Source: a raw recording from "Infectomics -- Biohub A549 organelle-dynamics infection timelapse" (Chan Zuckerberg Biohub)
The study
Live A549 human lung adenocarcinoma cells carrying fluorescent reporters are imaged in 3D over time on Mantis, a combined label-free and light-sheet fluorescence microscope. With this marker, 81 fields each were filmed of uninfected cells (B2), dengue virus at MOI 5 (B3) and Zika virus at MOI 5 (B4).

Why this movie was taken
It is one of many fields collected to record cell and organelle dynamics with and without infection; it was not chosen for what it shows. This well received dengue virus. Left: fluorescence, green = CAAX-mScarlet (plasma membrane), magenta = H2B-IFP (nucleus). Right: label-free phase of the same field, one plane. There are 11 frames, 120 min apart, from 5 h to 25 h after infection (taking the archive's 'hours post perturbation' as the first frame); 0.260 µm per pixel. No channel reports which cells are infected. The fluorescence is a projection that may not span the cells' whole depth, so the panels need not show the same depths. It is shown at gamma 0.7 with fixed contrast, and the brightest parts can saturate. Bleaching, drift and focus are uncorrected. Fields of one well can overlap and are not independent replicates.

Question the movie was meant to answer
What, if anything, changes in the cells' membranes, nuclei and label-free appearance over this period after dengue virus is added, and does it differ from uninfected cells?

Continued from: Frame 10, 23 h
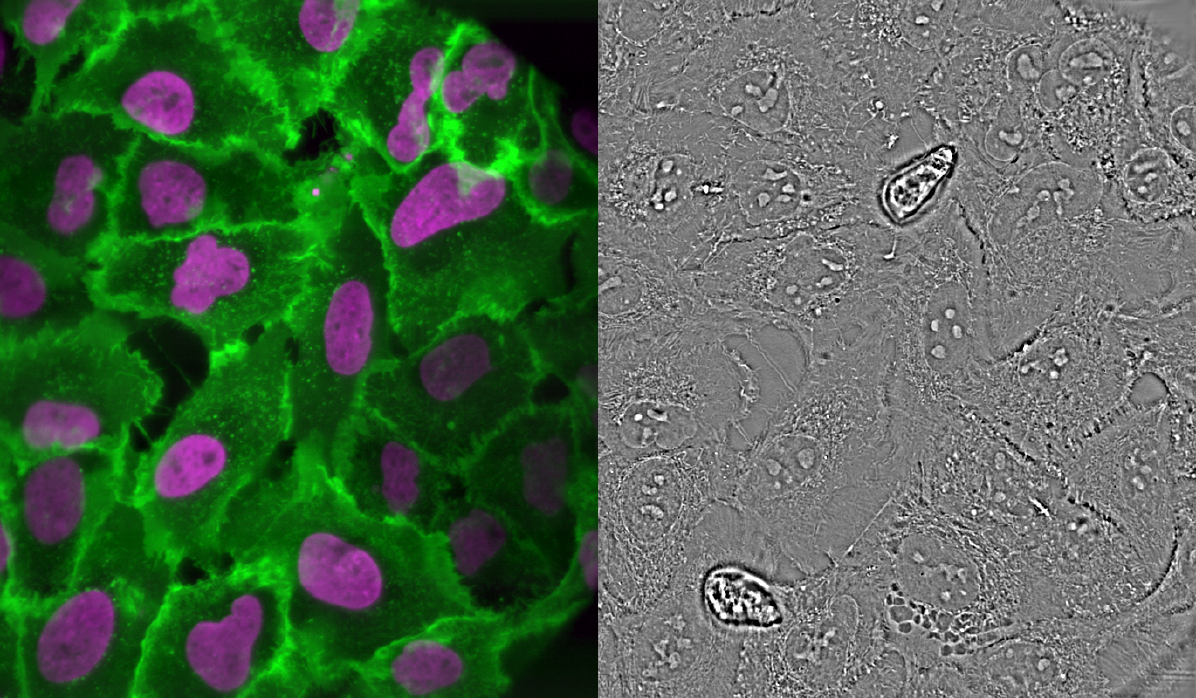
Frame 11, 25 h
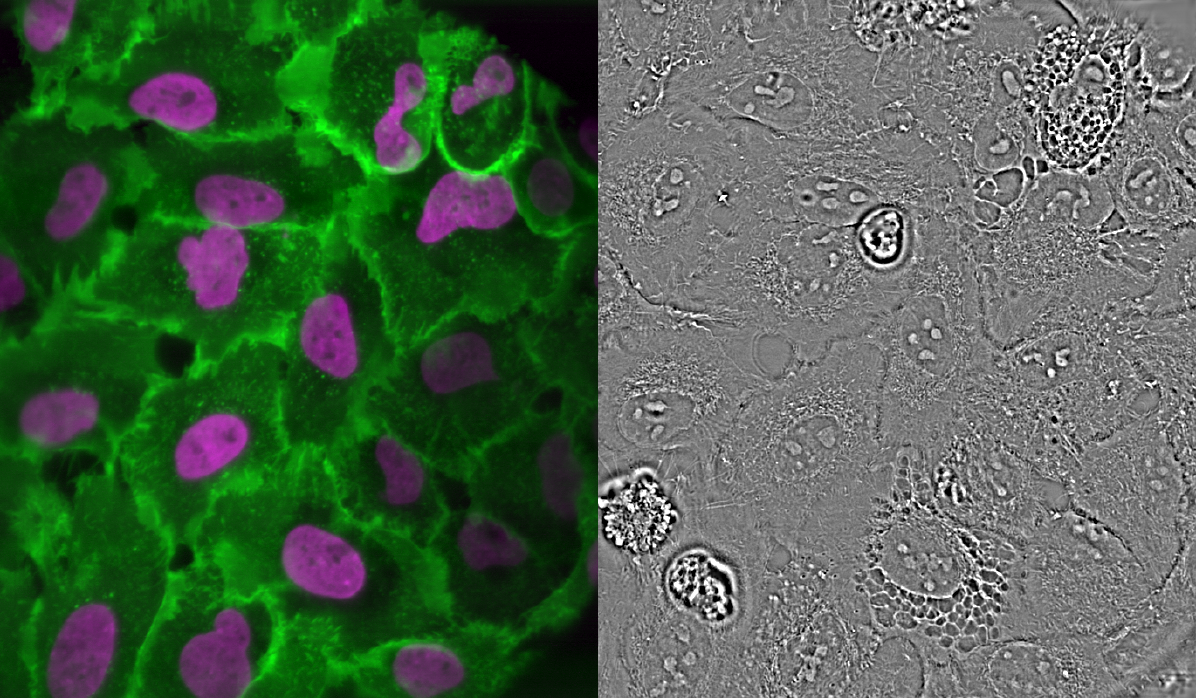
Vacuoles are spreading through at least two A549 cells, the most distinctive change so far. Beside the lower nucleus, the small cluster seen at 23 h has grown into a foam of rounded compartments largely surrounding it, yet that nucleus stays smooth with visible nucleoli. At the upper right, the cell with a lobed nucleus is now packed with similar compartments; it has a rounded CAAX-mScarlet border and a smaller nuclear profile. CAAX does not outline most compartments, showing only a small mesh at that cell's edge, so they may be swollen ER, though endosomal vacuoles remain possible. Zika virus, a related flavivirus, can cause ER-derived vacuolation [PMC6971992], but other stress can too. Cells in two other dengue-treated fields develop the same foam at 23 to 25 h, and none was seen in three uninfected fields.

A third cell, at the left, has lost its nucleus to a coarse, granular body without H2B specks. It may be dying, but a mitotic cell rounded above the projected depth could look similar. The two earlier bodies persist, the upper one now smaller and rounder.

Survivors have largely closed both openings. Vacuolation fits dengue cytotoxicity; tying it to infected cells requires a viral marker.

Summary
A549 cells form a motile sheet that trades overlap, contacts and neighbours while dividing. From 5 to 7 h, cells at the central gap flattened and neighbouring lamellae closed much of it. One mitosis was caught at 9 h. By 11 h its two probable daughters had re-formed nuclei with nucleoli, and by 17 h they had migrated about 84 µm apart. Further divisions at 7, 17 and 23 h are inferred from paired nuclei. Openings that appeared at 15 h were largely covered by a lamella at 17 h.

The state changed late. By 21 h the cell with the brightest H2B-IFP nucleus had probably died, leaving a dense granular body and bare substrate. A second probable death followed at 23 h and a possible third at 25 h, while survivors largely sealed the gaps. Vacuoles appeared beside one nucleus at 23 h, and by 25 h they packed at least two cells. Most other cells remained spread, with clear nucleoli.

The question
Largely answered for change over time, partly for the comparison. Nearly all cells looked viable through 19 h. Probable deaths then appear at 21 and 23 h, as lost H2B nuclei with dense phase bodies that never re-spread, and marked perinuclear vacuolation is present at 25 h. CAAX-mScarlet shows rearranged contacts, gaps and repair, but no membrane change across the whole sheet.

The late label-free change differs from uninfected cells in the fields compared. Vacuolated cells appear at 23 to 25 h in all three dengue-treated fields examined and in none of three uninfected fields. Strongly textured phase area at 25 h is about 4 to 8% of the field with dengue and below 1% without. Uninfected cells also divide, shift contacts and carry lobed nuclei, and their H2B dims by a similar amount, so those features are not dengue-specific. Deaths are too few to compare, because a rounded mitotic cell can lose its H2B signal for a frame, as one uninfected cell did. Each condition is one well, infected cells are unmarked and Zika was not compared, so dengue is the likely but unproven cause.

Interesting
1. Vacuoles surround a smooth, nucleolated nucleus at 25 h, and CAAX does not outline most of them. They could be swollen ER, as in the paraptosis-like response to Zika virus [PMC6971992], or enlarged endosomes. The vacuolation is certain, its origin is not. Test with ER, LAMP1 and lipid-droplet markers, then stain for dengue NS3 or dsRNA, with UV-inactivated-virus controls and replicate wells.

2. Lobed nuclei persist near the upper edge from 11 h, with two facing each other across a membrane border at 19 to 21 h; a cell there later vacuolates. This could reflect crowding, a weak lamina or a faulty division. Confidence in any link to vacuolation is low, since uninfected fields also hold lobed nuclei. Test with 10-minute imaging, lamin staining and lineage tracking.

3. The cell with the brightest H2B signal was the first spread cell seen to die, with no rise in CAAX puncta beforehand. High DNA content, reporter load or phototoxicity might sensitise cells. Confidence is low, from one cell. Test H2B intensity against death across all fields, with a caspase reporter and reduced light doses.

